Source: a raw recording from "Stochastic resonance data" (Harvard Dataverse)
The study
The authors isolate pacemaker cells from rabbit hearts, hold them in perforated-patch current clamp, inject sine-wave or noise currents of different amplitudes, and examine the role of stochastic resonance in these cells.

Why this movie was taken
It is one of forty calcium recordings, not chosen for what it shows; some may be repeat trials on one cell. No current is injected for 0-10 s (frames 1-250, the movie's own baseline); white-noise current of listed amplitude 50 pA is injected through the pipette for 10-20 s (frames 251-500). No drug is listed. Top: calcium indicator fluorescence (dye not recorded), grey, fixed contrast. Bottom: the same field as smoothed dF/F, black 0 to white 1.17, relative to each pixel's slowly varying 25th percentile; movement or focus shifts also show here. There are 500 frames of 40 ms, each averaging 16 camera frames at an inferred 400 per second, binned 2x2, so faster events are blurred. Before-noise and during-noise files were joined; depositors may have filtered in time. Pixel size is unknown and voltage is not shown. Other cells or debris may be in view; a straight horizontal step or fine grid is probably a camera artefact.

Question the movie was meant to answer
What calcium activity, if any, occurs without injected current and during noise, where and when, and does it differ between the two periods?

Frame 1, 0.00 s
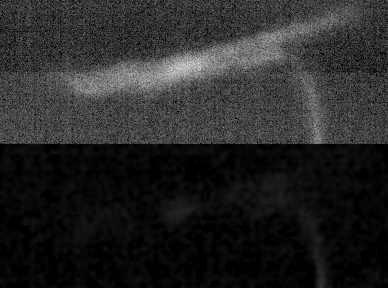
The subject is a single pacemaker cell from the rabbit sinoatrial node, long and slender as these cells typically are, with a tapering end. A thinner process curves away near that end; it could be a branch of the same cell or part of a neighbour. The brightest stretch, mid-cell, is probably the thicker region around the nucleus, where more dye lies in the light path, so raw brightness alone does not mean high calcium.

In sinoatrial cells generally, the funny current and local calcium releases from the sarcoplasmic reticulum, acting through sodium-calcium exchange, drive diastolic depolarization. At threshold, L-type channels open and ryanodine receptors release calcium along the whole cell; SERCA and the exchanger then clear it. A cell may instead be dormant, with only local releases and no action potentials. The experiment asks whether noise current can push such subthreshold activity over threshold, which is stochastic resonance.

At this moment, before any injected current, the cell is near its own low calcium level. The dF/F is almost flat along the body, with only slight elevations mid-cell and in the curved process. These could be weak local release, the tail of an earlier transient or slow drift; one frame cannot separate them, or show whether the cell is beating.

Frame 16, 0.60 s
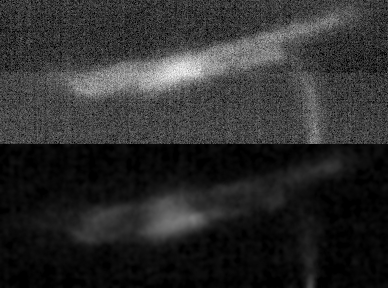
Without any injected current, the cell makes two linked local releases, and a rise along its whole length begins. The dF/F is flat through 0.20 s, then a release starts at 0.28 s on the tapering-end side of mid-cell and flares by 0.32 s. Until 0.48 s its brightest point travels toward the blunt end along one margin of the mid-cell region, over roughly an eighth of the cell's length, and dims. That fits a short propagating wavelet, in which calcium from one cluster of ryanodine receptors recruits the next.

The wavelet does not simply die. At 0.52–0.56 s a second release flares at the opposite margin, close to where the first one stopped, while the rest of the cell is only slightly raised.

By 0.60 s calcium is modestly raised from end to end, still highest at this site. The rise is the foot of something larger or a merging of local releases; its appearance at both ends at once favours an action potential starting to open L-type channels. The two releases come first, so they may have helped reach threshold through sodium-calcium exchange, but without voltage this is a guess.

The curved process relaxes back to its resting place by about 0.3 s, so its elevation at 0.00 s was partly movement, perhaps the end of an earlier contraction.

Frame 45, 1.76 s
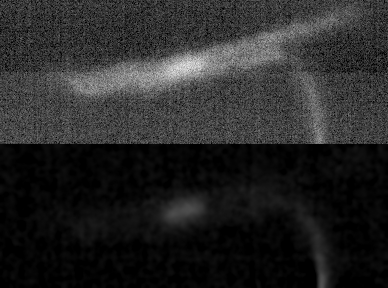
The cell is beating on its own before any current is injected. The modest rise at 0.60 s was leading into a full transient: calcium jumps along the whole cell by 0.64 s, peaks near 0.72 s, is nearly cleared by 1.00 s and is flat by 1.20 s. A second transient peaks near 1.52 s, 0.80 s after the first. Such near-synchronous rises and rapid clearance fit action-potential-triggered release, with SERCA and sodium-calcium exchange removing the calcium.

A local release again comes first: it appears just tapering-end-ward of mid-cell at 1.28 s, spreads toward the blunt end by 1.36–1.40 s, and the cell-wide jump follows. This is expected if late-diastolic release helps reach threshold, though order alone does not prove cause. At 0.80 s the mid-cell region rises less than its flanks, perhaps because its stores had just released.

At 1.76 s, a compact mid-cell signal outlasts the rest, probably slower-clearing nuclear calcium. In the raw fluorescence this stretch stays the brightest even at 1.20 s, when dF/F is flat, so thickness or extra dye there is real and calcium adds to it.

The curved process joins both transients: it brightens at 0.64 and 1.44 s while still at rest, and is pulled aside only afterwards, so its calcium rise is real and the swing is contraction.

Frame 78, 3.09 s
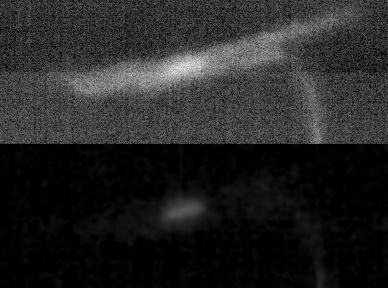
The cell takes a longer pause, then fires a third spontaneous beat. Calcium is flat at 2.00 and 2.20 s. Weak local signals then flicker at changing sites on both sides of mid-cell from 2.36 s, and by 2.65 s a distinct release flares at the cell margin just tapering-end-ward of the mid-cell spot, with a fainter patch toward the blunt end. The cell-wide rise follows at once, peaks near 2.81 s and is almost cleared by 3.09 s. The interval is roughly 1.3 s versus 0.80 s before, so baseline rhythm is irregular. A missed beat is unlikely, since its mid-cell afterglow should still show at 2.00 or 2.20 s. The releases shift position between beats, suggesting several ryanodine receptor clusters recover in late diastole and perhaps help the cell reach threshold.

The mid-cell spot is lower than its flanks near the peak, then outlasts them at 3.09 s, in the same place as at 1.76 s. This supports a nucleus filling and emptying slowly. Nuclear lag alone probably does not explain the weaker rise at 0.80 s, though: mid-cell then reached only about 0.6–0.7 of the flanks, against about 0.86 in the second and third beats. Only the first beat followed a strong release right at mid-cell, so partly emptied stores there remain a good explanation. The process and blunt end also shift during the transient, consistent with contraction.

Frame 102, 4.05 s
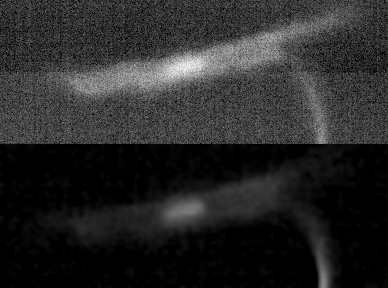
The cell fires a fourth spontaneous beat, roughly 1.05 s after the third, so the unstimulated rhythm remains irregular. Clearance finishes first: the nuclear-looking spot is faint at 3.25 s and gone by 3.41 s, leaving the body flat. A small release then appears just tapering-end-ward of that spot at 3.57 s, close to the 2.65 s release site, and is strongest at 3.61 s while most of the body is still flat. It is probably late-diastolic ryanodine receptor release, weak but clear of the noise. Fainter patches toward both ends join it by 3.65 s.

By 3.73 s calcium rises modestly along the cell, with brighter foci near both margins, and by 3.81 s the whole cell is high. The cell-wide rise suggests an action potential was already starting, with the late foci being local release before it or early triggered release. The margins then outshine the core, as expected in sinoatrial cells, where much release lies beneath the membrane, although contraction could exaggerate edges.

At 4.05 s most calcium has cleared and the nuclear spot again lags. The process remains displaced, so part of its lingering signal is movement.

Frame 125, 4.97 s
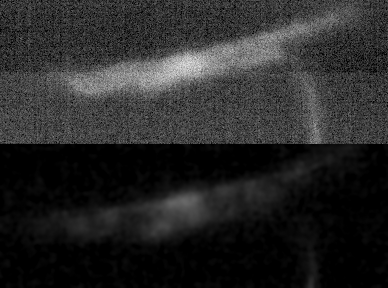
The cell recovers through a quiet diastole, then makes a strong local release that leads into its fifth spontaneous rise, still without injected current. The cytosol is already flat at 4.21 s, while the nuclear-looking spot drains until about 4.37 s, keeping its usual lag. Weak patches then come and go at changing sites between 4.57 and 4.81 s, on both sides of a dark mid-cell. They are small but clear of the noise, and probably late-diastolic ryanodine receptor releases.

At 4.89 s a release opens at mid-cell, and by 4.93 s it has two bright foci near opposite margins while the flanks are hardly raised. Only by 4.97 s is calcium up along the body, still strongest at the mid-cell margin. Here the order is clear: the local release precedes the cell-wide rise by about 0.1 s, as at 0.32–0.56 s, so it could drive late depolarization through sodium-calcium exchange. Whether the cell needed it to reach threshold is not shown. Because the middle leads rather than lags, this is release in the cytosol around the nucleus rather than nuclear filling. The process remains near its resting position, so contraction has not begun. The interval is about 1.25 s, so the rhythm stays slow and irregular.

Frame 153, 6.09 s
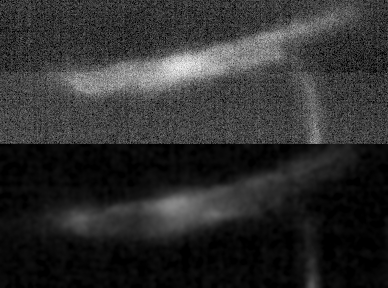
The cell completes its fifth spontaneous beat, rests, and begins a sixth from another local release, still without injected current. The 4.97 s rise was the foot of a full transient: calcium is high end to end by 5.05 s, the process and blunt end shift with contraction, and the cytosol has largely cleared by 5.33 s. The nuclear-looking spot again drains last, leaving the cell flat at 5.73 s.

Patches at 5.81–5.89 s are tiny. At 5.97 s a patch forms just tapering-end-ward of the nuclear-looking spot, and by 6.01 s it is a bright release while both ends remain almost flat. Its brightest point then moves toward the blunt end across the nuclear region, and by 6.09 s calcium is up along the body, still highest there, with weaker foci at the blunt end and tapering-end-ward of mid-cell. The movement suggests a short wave recruiting neighbouring ryanodine receptor clusters, much like the one at 0.32–0.48 s. It precedes the steep cell-wide rise by about 0.1 s, as at 4.89 s. The repeated lead points to favoured release sites around the nucleus, though voltage would be needed to show that they set threshold.

The process brightens near its resting position, so some of its signal is real calcium. The last three intervals (about 1.05–1.25 s) are steadier than the first two.

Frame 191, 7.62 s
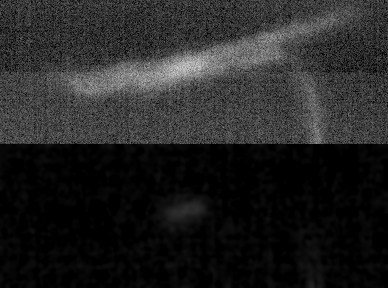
The cell finishes its sixth spontaneous beat, releases calcium locally soon afterwards, rests, and fires a seventh, still without injected current. Calcium is high end to end at 6.17–6.33 s, and by 6.61 s SERCA and sodium-calcium exchange have probably returned the cytosol almost to baseline. While the nuclear-looking spot is still draining, a small release appears at its tapering-end side at 6.69 s and fades by 6.77 s without starting a beat. It shows that ryanodine receptors there can reopen within about half a second of the peak. The body is flat at 6.85 s.

Faint foci return at 7.05 s around mid-cell and toward both ends. At 7.09 s a compact focus stands out at the margin just tapering-end-ward of mid-cell, over a faint rise along much of the cell. It sits at the weaker of the two mid-cell foci seen at 6.09 s, and near the 2.65 s release. At least two ryanodine receptor sites therefore recur, and the lead alternates, which weakens the idea of one favoured cluster. The faint wider rise could be spreading local release or an action potential just beginning.

By 7.21 s the whole cell is high, and the process then shifts with contraction; at 7.62 s only the nuclear spot clearly remains. The interval is about 1.05 s, within the recent range.

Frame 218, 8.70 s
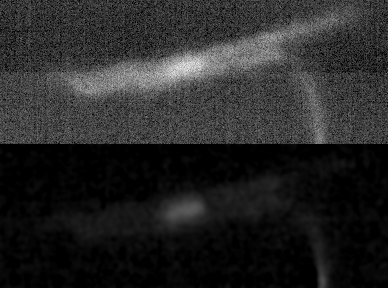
The cell rests and then fires its eighth spontaneous beat, still without injected current. The nuclear-looking spot has drained by 7.78 s and the body is flat at 7.98 s; faint patches at 7.78 and 8.18 s barely exceed noise, so they are weak evidence for diastolic release.

By 8.34 s calcium is rising unevenly along the cell, led by two adjoining foci at the blunt-end edge of the nuclear-looking region. Part of that region stays darker between these foci and the broader rise toward the tapering end, again consistent with a nucleus that fills late. The foci may be ryanodine receptor clusters firing just before the action potential, or the first sites it triggers.

Calcium is high end to end at 8.50 s, with the process displaced by contraction. By 8.70 s SERCA and sodium-calcium exchange have probably removed most of it, leaving a low cytosolic tail and the slower nuclear spot. At about 1.1–1.2 s after the seventh, this beat keeps the recent rhythm, while the leading site varies again.

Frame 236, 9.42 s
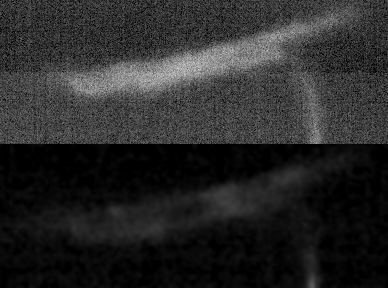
The cell shows several separate local releases in the diastole before a ninth spontaneous rise, still without injected current. The nuclear-looking spot drains until about 8.94 s and the body is flat at 9.06 s. At 9.18 s a discrete release appears at the tapering-end side of that spot, and it has gone by 9.30 s. It is far weaker than the releases at 0.32, 4.93 or 6.01 s, but it stands alone. Two separate foci then stand out toward the blunt end, with a faint patch on the tapering side. The dark gap between the sites suggests independent ryanodine receptor clusters rather than one travelling wave.

By 9.42 s calcium is modestly raised end to end, strongest near the faint tapering-side patch, while the nuclear-looking region lags again. The 9.18 s release came and went against a flat body, some 0.25 s before the steep rise, so it was probably true diastolic release rather than an early triggered response. That early timing also means it did not itself start the beat; with the later foci it could still add depolarizing exchange current, which is unproven without voltage. The interval is about 1.1 s, so the recent rhythm holds.

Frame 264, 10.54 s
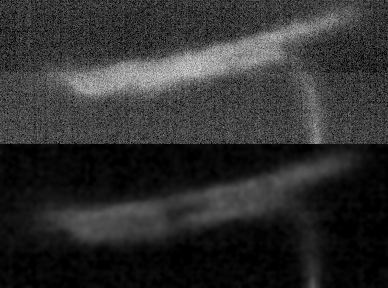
The cell completes its ninth beat, the last of the baseline, and begins its first cell-wide rise during the noise. Calcium is high end to end at 9.62 s as the process swings with contraction, and the cytosol is nearly cleared by 9.78 s, leaving the nuclear-looking spot, which is almost drained by 9.98 s. Baseline therefore holds nine spontaneous beats, so this is an active pacemaker cell, not a dormant one.

After noise begins at 10 s, faint patches at 10.18 and 10.34 s barely exceed background, giving no clear diastolic release. By 10.54 s calcium is up at both ends and in the process without a dominant focus, which fits a trigger from membrane excitation. The darker mid-cell zone matches the late-draining spot, strengthening the nuclear reading.

This rise could be the next spontaneous beat or one advanced by current. Its apparent 1.1 s spacing crosses the join between files, so it cannot measure rhythm; later intervals must show any noise effect.

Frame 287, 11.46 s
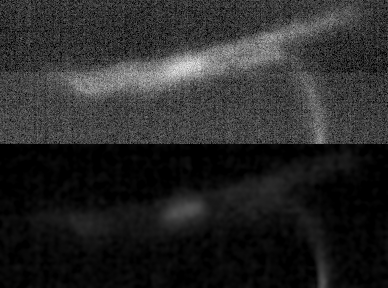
Under noise, the cell completes one beat and fires another early and weaker one. Calcium peaks end to end near 10.62 s, with the process swung by contraction, and the cytosol is flat again by 10.98 s. The nuclear-looking spot is still draining, and not quite empty, at 11.14 s. By 11.22 s a second transient fills the cell, and by 11.46 s only a low cytosolic tail and the nuclear spot remain in the body, so clearance by SERCA and sodium-calcium exchange looks as quick as before.

The interval is about 0.65 s, shorter than any at baseline, where the shortest was 0.80 s and most were 1.05–1.25 s. Injected current may have carried the membrane to threshold early, but one short interval could be chance. At 11.10–11.14 s there are only very faint patches, so no clear local release leads this beat.

The second transient is truly smaller: its peak dF/F along the body is 0.78 against 0.94, and it is briefer. After so short a rest, stores may not have refilled or ryanodine receptors and L-type channels may not have recovered. The nuclear-looking region keeps level with its flanks this time, as expected if it still held calcium from the beat before.

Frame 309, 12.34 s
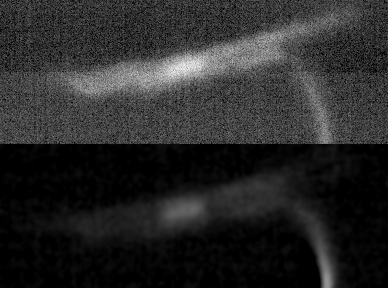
The cell makes a small rise that fails, then fires its third beat under noise. The cytosol is flat by 11.62 s, with only a trace left in the nuclear-looking spot. At 11.74 s weak patches appear, strongest tapering-end-ward of that spot, and by 11.78 s calcium is faintly raised from end to end before falling back to flat by 11.86 s. Patches spreading by local release could do this, but the near-simultaneous rise along the cell also fits a brief depolarization, perhaps noise-driven, that opened some calcium channels without reaching threshold. At 11.90 s one small focus stands out toward the blunt end, joined by a second, so diastolic ryanodine receptor release persists under noise.

Calcium is unevenly raised at both ends at 11.98 s and high end to end by 12.06 s. That abruptness fits an action potential, triggered by either intrinsic depolarization or injected current. Contraction swings the process by 12.18 s, and by 12.34 s only a cytosolic tail and the nuclear spot remain in the body.

The interval is about 0.80 s, a second short one against 1.05–1.25 s for most of baseline, so faster firing under noise looks more likely, though still on few beats. This beat peaks as high as the first noise beat (0.94), after more rest than the weak second one had, so incomplete recovery remains a good reason for that one's size.

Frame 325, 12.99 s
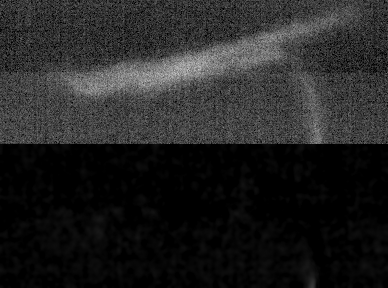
The cell now rests longer than it did after either of its last two beats, so noise is not simply holding it at a faster rate. The cytosol is flat by 12.46 s. The nuclear-looking spot fades through 12.55 s and is gone by 12.67 s, its usual lag, so calcium removal looks unchanged.

About 0.95 s or more has passed since the third noise-period rise began, against roughly 0.75 s before, and the body is still flat at 12.99 s. This weakens the earlier case for sustained faster firing. White noise can hyperpolarize as well as depolarize, so it could delay one beat and advance another, but this cell was also irregular without current.

A faint patch appears near the base of the curved process at 12.67 s and again at 12.87 s, absent between and after. It could be a weak recurring ryanodine receptor release, but it barely exceeds noise and no cell-wide rise has followed yet.

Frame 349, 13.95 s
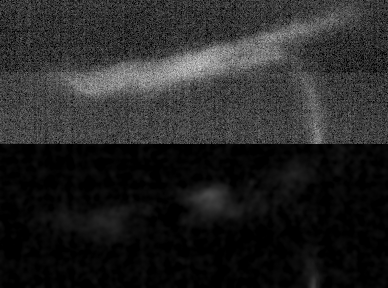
The cell ends its long rest with a fourth beat under noise, then begins new calcium release. The body goes from flat at 12.99 s to raised end to end at 13.03 s and near its peak by 13.11 s, with no local release beforehand, as expected for an action potential. By 13.31 s only a cytosolic tail and the nuclear-looking spot remain, and that spot is nearly drained by 13.47 s. The interval is about 1.0 s, just short of the recent baseline range, so firing under noise is irregular rather than steadily faster.

After a flat body at 13.63 s and again at 13.79–13.87 s, a release appears at 13.91 s on the tapering-end side of the nuclear-looking region, near the 9.18 s site, with weaker patches toward both ends, and all persist at 13.95 s. The site lies close to a band that was darker than its neighbours at 13.31 s. Strong SERCA uptake there might refill stores early, though contraction could also have made the band. The release may be diastolic, or the wider patches may mark an action potential starting about 0.9 s after the last. It is the strongest local release before any noise-period rise so far.

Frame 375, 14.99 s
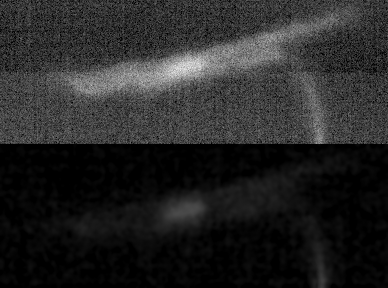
The cell completes its fifth beat under noise and adds a sixth, smaller one after only a short rest. The release at 13.95 s led into this fifth transient: calcium is high end to end by 14.03 s and peaks at 14.07 s, brightest along the margins as expected for release beneath the membrane, and the process then swings with contraction. The local site may have helped reach threshold, or been an early responder.

Cytosolic calcium is mostly cleared by 14.31 s, the nuclear-looking spot is almost drained by 14.47 s, and the body is flat at 14.63 s. Calcium then rises evenly along the cell from 14.67 s, with no local release first, and peaks at 14.75 s. The two beats are 0.71 s apart. The sixth is lower at its peak (body dF/F 0.81 against 0.89), as the early second noise beat was, which again suggests that release has not fully recovered after a short rest.

Noise-period intervals now run from 0.65 to 1.03 s, averaging about 0.83 s against 1.10 s at baseline. Firing therefore looks modestly faster but still irregular; without voltage, which beats the current triggered is unknown.

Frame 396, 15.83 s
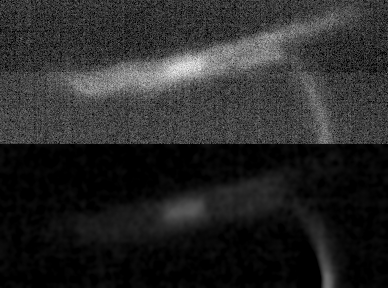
The cell fires its seventh beat under noise, about 0.85 s after the sixth judging by their matching afterglows, so the noise-period average stays near 0.85 s. The nuclear-looking spot is almost drained at 15.15 s, and the body stays flat through 15.39 s with no clear local release. Calcium then fills the cell by 15.55 s, an abruptness that again favours an action potential. A diastolic release that was brief or out of focus could have been missed.

At 15.55 s the process is bright but still close to its resting position, and by 15.71 s it has swung sideways. Calcium therefore rises in it before contraction moves it, which is good evidence for a real transient there.

The nuclear reading gets its clearest support: a dim pocket sits between brighter margins at 15.55 s, nearly matches its surroundings by 15.71 s and outlasts them at 15.83 s. Calcium probably diffuses in through nuclear pores and leaves slowly, while SERCA and sodium-calcium exchange clear the cytosol.

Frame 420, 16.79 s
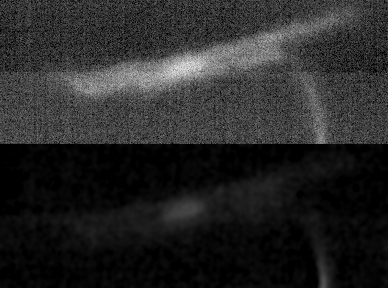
The cell fires its eighth beat under noise, about 0.96 s after the seventh, so the noise-period average stays near 0.85 s. The nuclear-looking spot has drained by 16.15 s and the body is still flat at 16.31 s. Very faint foci surround the nuclear-looking pocket at 16.43 s. Calcium is then moderately raised end to end by 16.47 s and highest by 16.55 s, with the nuclear pocket dark, then filled, then the last to clear at 16.79 s. The process again brightens before contraction swings it, and the blunt end visibly pulls in at 16.63 s.

A difference between the periods is emerging. Before each baseline beat, while the body was still near rest, a local focus reached a dF/F of about 0.16–0.48. Before most noise-period beats, including the last two, foci reach only about 0.1 or less; the 13.91 s release, at 0.22, is the exception. Local release is therefore weaker and briefer before beats under noise, though not absent. Injected depolarization may bring the membrane to threshold before late-diastolic ryanodine receptor releases develop. Shorter rests could also leave less time for them to grow, so the cause remains a guess.

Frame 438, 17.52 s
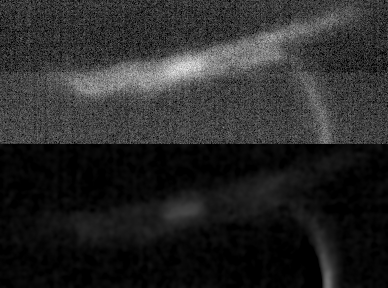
The cell fires its ninth beat under noise, about 0.74 s after the eighth. Onset to onset, eight noise-period intervals now average about 0.83 s, against 1.10 s for eight at baseline. Modestly faster firing looks more convincing, although this is one recording and the rhythm is irregular in both periods.

The nuclear-looking spot is almost drained at 16.91 s and the body is flat at 17.03 s. From 17.11 s calcium is faintly and unevenly raised along the cell, with patches tapering-end-ward of that spot at 17.15 s and a stronger focus there at 17.19 s, before filling it by 17.27 s. These may be ryanodine receptor releases or the first response to an action potential. This onset resembles the slower, focal baseline ones, so the weaker pre-beat release under noise is a tendency with exceptions.

At 17.39 s the band near the patches is darker than its neighbours, as at 13.31 s. That earlier beat had no local release beforehand, so early release and clearance are not needed to explain the band; faster uptake there, or contraction, which has swung the process, would do. The transient peaks at 0.78 in body dF/F, another lower peak after a short rest.

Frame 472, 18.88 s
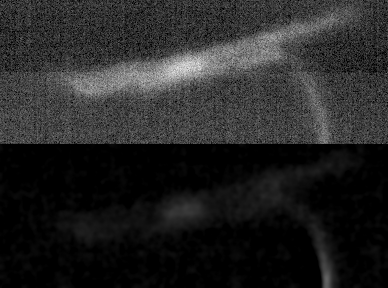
The cell fires its tenth and eleventh beats under noise, only 0.62 s apart, the shortest interval yet. After a flat body at 17.76 s, calcium rises faintly and broadly on both sides of the dark nuclear-looking pocket at 17.96 s. With no dominant focus, this fits an action potential just starting, as at 10.54 s, better than local release. By 18.04 s the cell is full, and by 18.20 s contraction has swung the process.

At 18.44 s the cytosol is flat and the nuclear-looking spot holds a trace, which has gone by 18.52 s. At 18.60 s calcium is raised along the whole cell with the pocket dark again and no local focus beforehand. This eleventh transient is the weakest of the recording, peaking at 0.67 in body dF/F against 0.85 for the tenth, and by 18.88 s it has nearly cleared. Small transients have followed most of the short rests under noise (0.78 after 0.65 s, 0.81 after 0.71 s), so release probably recovers only partly in that time. Incomplete store refilling, ryanodine receptor refractoriness or a smaller L-type current could each cause this.

Ten noise-period intervals now average about 0.8 s, against 1.1 s at baseline. Injected current may have advanced the eleventh beat, but without voltage that is a guess.

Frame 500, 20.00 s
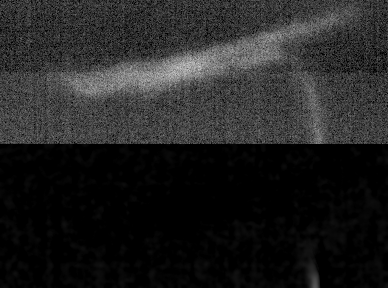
The cell fires its twelfth beat under noise 0.65 s after the eleventh, then makes a small calcium rise that does not become a beat. The body is flat at 19.08 s. By 19.24 s calcium is raised end to end around the dark nuclear-looking pocket, and it peaks near 19.36 s; at 19.64 s little but the nuclear spot remains. This beat reaches 0.83 in body dF/F after a rest almost as short as the last, so rest alone does not set transient size.

From 19.80 s calcium rises faintly along the whole cell together, with a weak focus at the mid-cell margin; it is highest at 19.84 s and gone by 19.96 s. This could be spreading ryanodine receptor release or a depolarization that failed to reach threshold. It resembles the failed end-to-end rise at 11.78 s, so it is probably not just an artefact of the record's end. Such rises weaken my use of faint broad onsets, as at 17.96 s, to identify starting action potentials.

Overall, the cell beats spontaneously nine times at baseline and twelve under noise, with mean intervals of about 1.1 and 0.8 s and smaller, more variable transients under noise. That fits modest acceleration of an already active pacemaker, but one recording without voltage cannot establish stochastic resonance.

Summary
This rabbit sinoatrial cell is an active pacemaker. Each beat raises calcium along its whole length, as expected when an action potential opens L-type channels and triggers ryanodine receptors; SERCA and sodium-calcium exchange then probably clear the cytosol. The curved process brightens, then is swung by contraction. Without current, the cell beats nine times, at intervals of 0.80, 1.28 and then 1.05–1.26 s. Local releases precede or accompany the foot of every baseline rise. The strongest (0.32–0.56, 4.89, 6.01 s) open around mid-cell about 0.1 s or more before the steep rise, and two of them travel a short way as wavelets. Some releases start no beat (6.69 s). Under noise it beats twelve times, at intervals of 0.62–1.03 s, with smaller, more variable transients. At 10.54 s the rise is broad around a dark mid-cell pocket, probably the nucleus, which fills late and drains last (14.99 s). Two faint end-to-end rises under noise (11.78, 19.84 s) fail to become beats.

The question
The movie answers this partly. Calcium activity is clear in both periods: recurrent cell-wide transients, plus smaller local releases mostly mid-cell and on either side of it. Mean interval falls from 1.10 s (eight baseline intervals) to 0.79 s (eleven under noise), and peak body dF/F from about 0.96 to about 0.84. The closest pair rises at 17.99 and 18.61 s, but the rest before 13.03 s shows that noise does not impose a steady faster rate. Local foci before beats are weaker under noise (mostly 0.13 or less, against 0.16–0.48). Recording 603, which looks like the same cell with the same listed current, keeps its mean interval (0.65 and 0.64 s), so acceleration is not a consistent effect. One recording without voltage cannot separate noise effects from spontaneous variation or establish stochastic resonance.

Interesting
1. The mid-cell pocket stays dark as the cytosol rises and outlasts it (10.54, 14.99 s). In rat ventricular cells, nuclear calcium rises late and decays slowly, mainly by diffusion through pores (PMC6373492). Faster beating might raise mean nuclear calcium and affect transcription. I am fairly confident of a nucleus, though no nuclear stain is shown; a DNA dye or nuclear-targeted indicator would test it.

2. Early release sites vary but cluster around the nuclear-looking region (0.32, 2.65, 4.89, 6.01, 13.91 s). In rabbit cells, the timing of such releases predicts cycle length (PMC3695077). After the strong 0.32–0.56 s releases, mid-cell reaches only about 0.65 of its flanks, as if its stores were partly spent. I am confident that release can come first, less so that it sets threshold. Faster confocal imaging with voltage, then low-dose ryanodine, would test this.

3. Under noise, transient size tends to follow the preceding rest: the weakest (0.67) comes after 0.62 s, the largest after 0.80 s or more. Store refilling, ryanodine receptor recovery or L-type availability may limit early beats. I am moderately confident, since 19.36 s is a partial exception. Paired current pulses with voltage, and caffeine-tested store content, would separate these.

